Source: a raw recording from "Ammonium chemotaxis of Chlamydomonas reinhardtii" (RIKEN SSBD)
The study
Wild-type strains, motility, phototaxis and ammonium-transport mutants and AGG1 transgenic lines of this green alga were photographed in Petri dishes over about 24 h while ammonium diffused from an agarose block.

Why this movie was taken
It is one of three similar pf18 (CC-1036) records; pf18 has paralysed cilia and can glide but not swim. Two dishes are seen from above. Left: 20 mm agarose blocks at left and right; by the published protocol one holds 21 mM NH4Cl and one none, but which is which is not marked. Right: no blocks; a phototaxis assay under one-sided light, inferred from file names, direction unknown. Protocol: ammonium-free liquid about 2 mm deep, 10^6 cells/ml, even white light for the ammonium assay. Green is the algae's own pigment and reflects local cell density, from movement or growth; single cells are not resolved. Frames 1, 2, 3, 5 and 9 are photos at 0.0, 2.9, 6.4, 11.9 and 24.7 h, the first at setup; the others are black (no photo). About 240 µm/pixel, estimated. Dishes were cropped, centred and rescaled, so small shifts remain; exposure, tint and glare vary.

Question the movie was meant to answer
Does the distribution of green in a dish of cells that cannot swim change over about 24 h with an ammonium block or one-sided light, and if so when and where?

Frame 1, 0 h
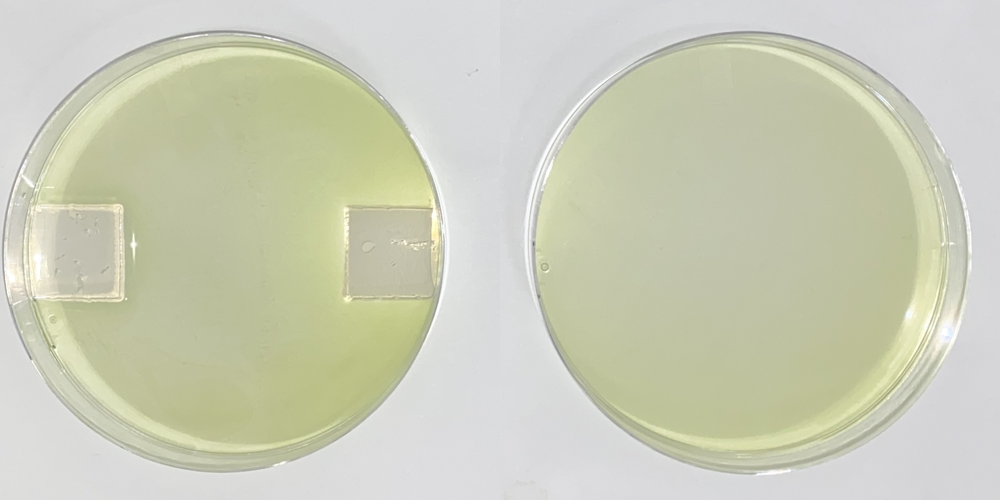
Each dish holds a thin layer of *Chlamydomonas*, whose chlorophyll makes local pigment a proxy for cell density. Wild-type cells swim by beating two cilia and steer by light sensed at the eyespot, and they also move in response to ammonium, a nitrogen source. In pf18, known from other work to lack the ciliary central-pair microtubules, the cilia are paralysed. The cells can still glide at about a micrometre per second, with intraflagellar transport motors pulling on cilia stuck to a surface, so they must probably first sink to the floor, 2 mm at most.

One agarose block should release ammonium, which diffuses only centimetres in a day; the other is the control. The second dish tests one-sided light. Together they ask whether cells can redistribute without swimming; growth near ammonium could also deepen pigment.

At setup, the cells are spread throughout both dishes, almost evenly in the light-assay dish, and both blocks look free of pigment. The block dish already looks more pigmented around the right-hand block and along the nearby wall. No ammonium response could have built this so soon; uneven pouring, disturbance when placing the blocks, or illumination probably did. That bias is the baseline for judging later accumulation.

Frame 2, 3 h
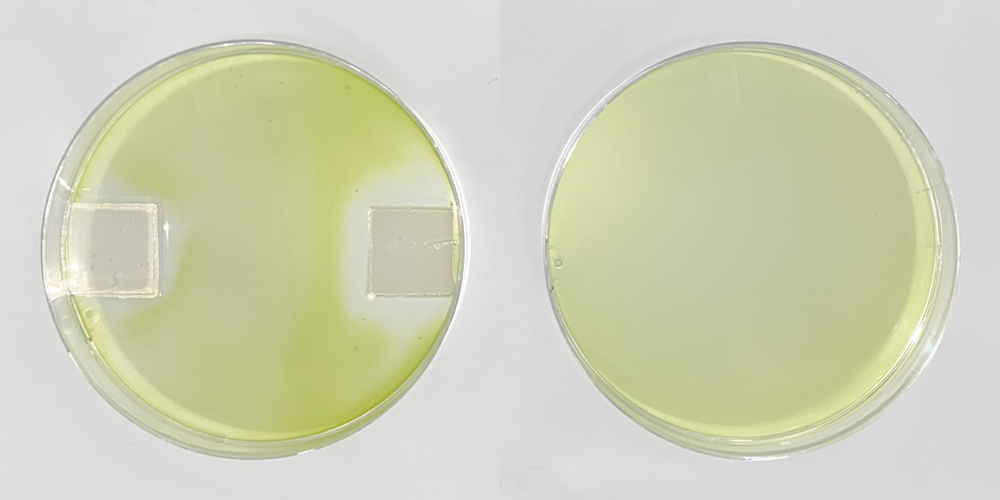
The cells have been displaced from around both blocks: each now sits in a pigment-poor zone, wider around the right-hand one, and pigment is concentrated beyond it. On the right, the densest band faces the block and runs across the dish, while more pigment lies along the wall on either side of the block. Mean pigment rose by about a quarter in both dishes alike, so the block dish has mainly been rearranged; bleaching or death would have lowered its share, and growth cannot clear a zone.

The margin retreated about 4 to 5 mm from the left block and 6 mm from the face of the right one, but 10 mm or more beside the right block. Gliding at about 1 µm/s would manage that only if cells went straight outward throughout, whereas gliding starts and stops with the pausing of transport trains (PMC3679542). Passive transport is therefore more likely: probably solutes leaving the agarose drove a slow flow along the floor, carrying sunken cells. Diffusiophoresis or directed gliding remain possible. Because both blocks cleared, as they also do in sister dishes of paralysed cells, ammonium alone cannot explain it, though it might explain the larger zone.

In the light dish, the cells show no convincing redistribution, so the clearing depends on the blocks and these cells show no detectable phototaxis yet.

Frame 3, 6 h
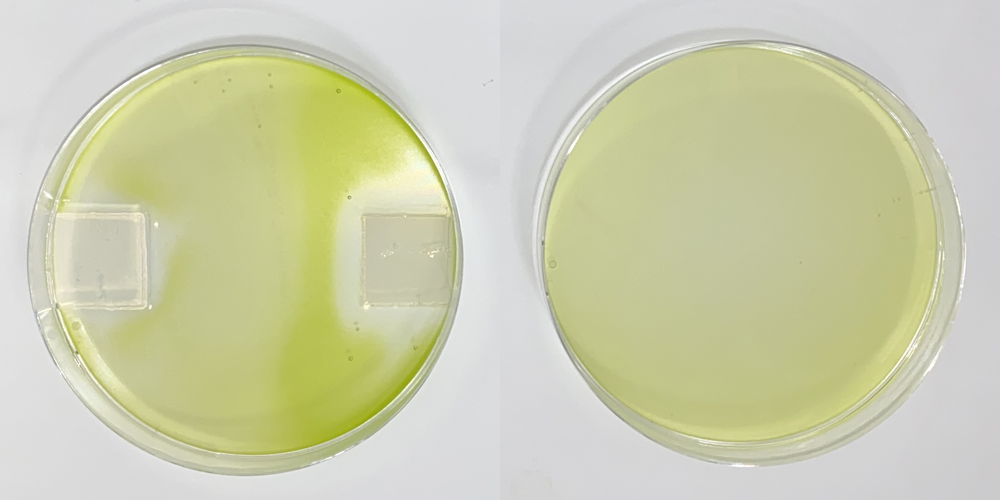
The cells are no longer being driven outward, but pigment is building up in the band that faces the right-hand block. The band's inner margin still stands about 6 mm from the agarose, although sustained outward gliding at 1 µm/s would have carried it about 12 mm further. That weakens continuous directed gliding and fits an early flow that died away, probably as solute gradients relaxed, leaving sunken cells where they were carried.

Both dishes have greened by roughly a quarter to a third, including the light dish, which has no block. This general rise needs no added ammonium: residual chlorophyll synthesis or growth, settling of cells onto the floor, or the camera's rendering could each produce it. The streaks around the left block deepen only in step with it. The band facing the right-hand block gains about half, and pigment along the nearby wall intensifies even more. This excess suggests, but does not prove, that the right block holds the ammonium. Cells there may be gathering from nearby, by residual flow or gliding, or growing and making chlorophyll.

In the light dish the cells remain broadly even despite the greening, so there is still no detectable phototaxis.

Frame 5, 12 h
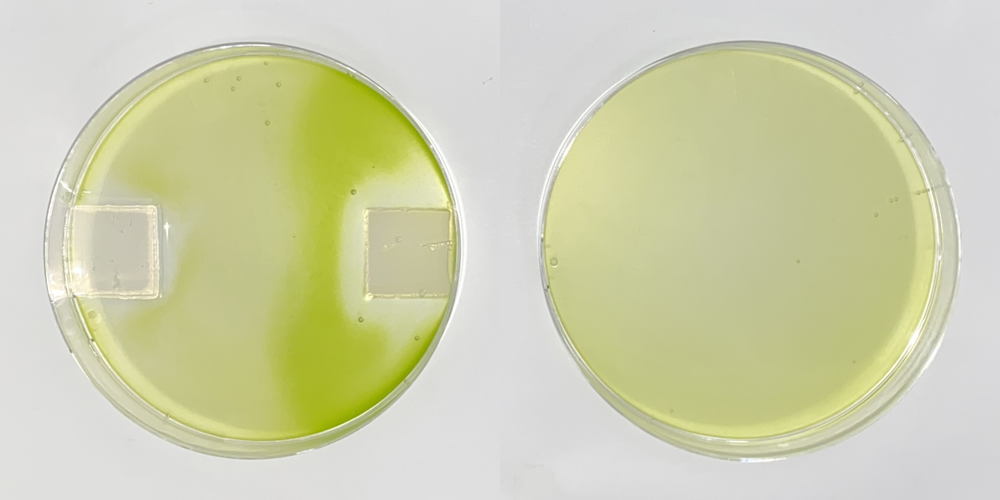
The cells in the band facing the right-hand block are gaining pigment without travelling far. The band is now deep and continuous, merging with pigment along the nearby wall, yet its outer edge has moved only about 2 mm toward the dish centre. Its inner margin still stands about 6 mm from the agarose. Directed gliding at 1 µm/s could have covered about 20 mm, so the cells show no sustained travel toward or away from the block.

Local growth or chlorophyll synthesis now looks more likely than continued gathering. The band's pigment signal has risen by about two thirds, while the dish centre and left side, far from losing cells, have held level or gained slightly, as has the light dish. Diffusing ammonium should have spread one to two centimetres, enough to feed this band and relieve nitrogen starvation. The cleared zone beside the right block has begun to take on a faint tint, from a few cells or from light scattered by the band. Around the left block, the streaks and the clear gap are unchanged, so the cells there are neither dispersing nor multiplying appreciably. In two sister pf18 dishes the greening is also stronger beside the right-hand block by this time, which strengthens the guess that ammonium is on that side.

The light dish greens only slightly and does not become visibly polarised, so phototaxis remains undetected.

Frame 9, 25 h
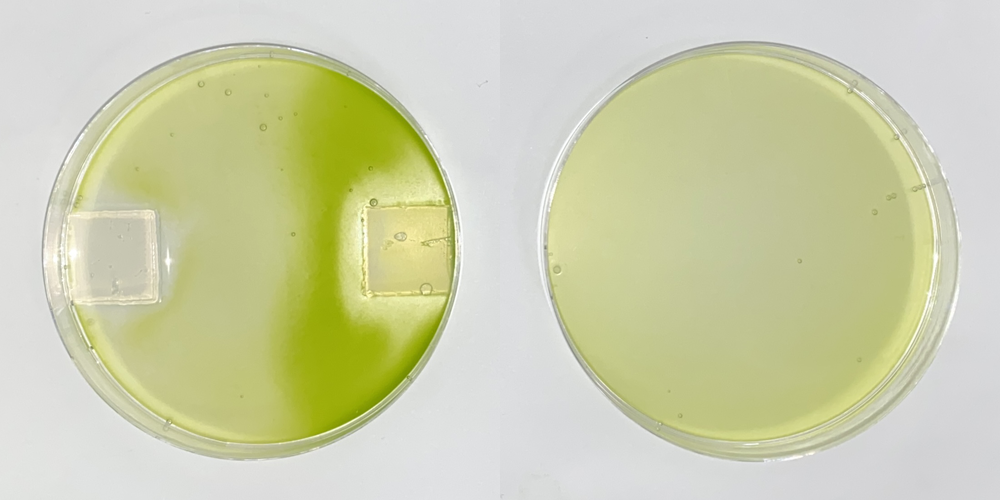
The cells in the band facing the right-hand block have kept gaining pigment where they already were, so the band and the adjoining wall are the deepest green in either dish, dense enough that the photo understates the gain. The band's inner margin still lies about 6 mm from the agarose and its outer edge has hardly advanced, although directed gliding at 1 µm/s could have covered over 40 mm since 12 h. Nothing was lost elsewhere: the left side, the dish centre and the light dish have all levelled off. This favours local division and chlorophyll synthesis, probably fed by ammonium from the right block, over chemotaxis, which pf18 also lacked in a flow-free lane assay (PMC11621555). Nitrogen-starved wild-type cultures regain their chlorophyll within 24 h of resupply and more than double in mass (PMC4320484), but without cell counts here division and greening cannot be separated.

Green has also deepened in the gap between that block and the wall, and the tint of the cleared zone and of the block itself has grown, as if scarce cells there are multiplying or drifting in. The same tint appears on the right block, and hardly at all on the left one, in two sister pf18 dishes, which makes glare alone less likely. The left block's surroundings stay sparse, with the same faint streaks.

The light dish remains broadly even, so without swimming these cells show no detectable phototaxis by 25 h.

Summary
*Chlamydomonas* pf18 cells, with paralysed cilia, can relocate only by slow gliding, sinking or drifting, while ammonium can feed growth and chlorophyll synthesis. At 0 h the cells were spread through both dishes, with pigment already biased toward the right-hand block. By 3 h they had been cleared from around both blocks and had collected beyond the cleared zones, most strongly in a band facing the right-hand block. Speed and two-sided clearing favour passive transport, probably solute-driven flow, over sustained gliding.

From 6 to 25 h the band's inner margin stayed about 6 mm from the agarose while the band deepened and merged with pigment along the nearby wall. Until about 12 h both dishes also greened modestly throughout, then the left side, the dish centre and the light dish levelled off while the right-hand side kept gaining. Some gathering may have contributed early. Later, with no matching loss anywhere, local division, chlorophyll synthesis or both fit better, probably fed by ammonium from the right-hand block. The left block's clear gap and faint streaks persisted, and the light dish stayed broadly even throughout.

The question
Partly answered. In the block dish, the distribution of green does change without swimming: zones around both blocks clear between 0 and 2.9 h (frames 1 and 2), then green deepens in the band and along the wall near the right-hand block (frames 3, 5 and 9). In the light dish, overall green rises by about 70% up to 12 h and then stops, but its distribution does not change convincingly in any of the five photos. No phototaxis is detected, though the light direction is unknown and weak shifts could be hidden by glare.

The movie does not show ammonium chemotaxis. The ammonium block is unmarked, the starting pigment was uneven, both blocks cleared, and growth cannot be fully separated from movement. In a flow-free lane assay, pf18 likewise showed no ammonium chemotaxis (PMC11621555).

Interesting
1. Cells cleared from around both blocks within 3 h, as they also did in sister dishes of pf18 and of pf14, another paralysed mutant. Agarose itself, through solute leakage, density flow or diffusiophoresis, may move non-swimming cells, which would matter for reading the swimmers' assays. Confidence is high for the clearing, low for the mechanism. Test with killed cells, cell-sized beads and agarose equilibrated in the assay medium.

2. After about 12 h greening continued only on the right-hand side, while the left side and the ammonium-free light dish had stopped gaining. The early, dish-wide rise could be residual nitrogen, settling or image rendering; the later, local one could be a growth or chlorophyll map of ammonium supply, seeded by the early band. All four sister dishes of paralysed cells also ended greener near the right-hand block. Confidence is moderate. Test by swapping the blocks, starting from an even layer, and measuring cell counts, chlorophyll per cell and ammonium by position.

3. The right-hand block and its cleared zone took on a yellow-green tint, faint at 12 h and plain by 25 h, unlike the left block; two sister pf18 dishes show the same. Cells may be colonising the agarose surface or underside, by gliding or growth, though light scattered from the dense band could contribute. Confidence is low to moderate. Test with chlorophyll fluorescence microscopy of the blocks and time-lapse of the floor, adding a mutant that cannot glide.

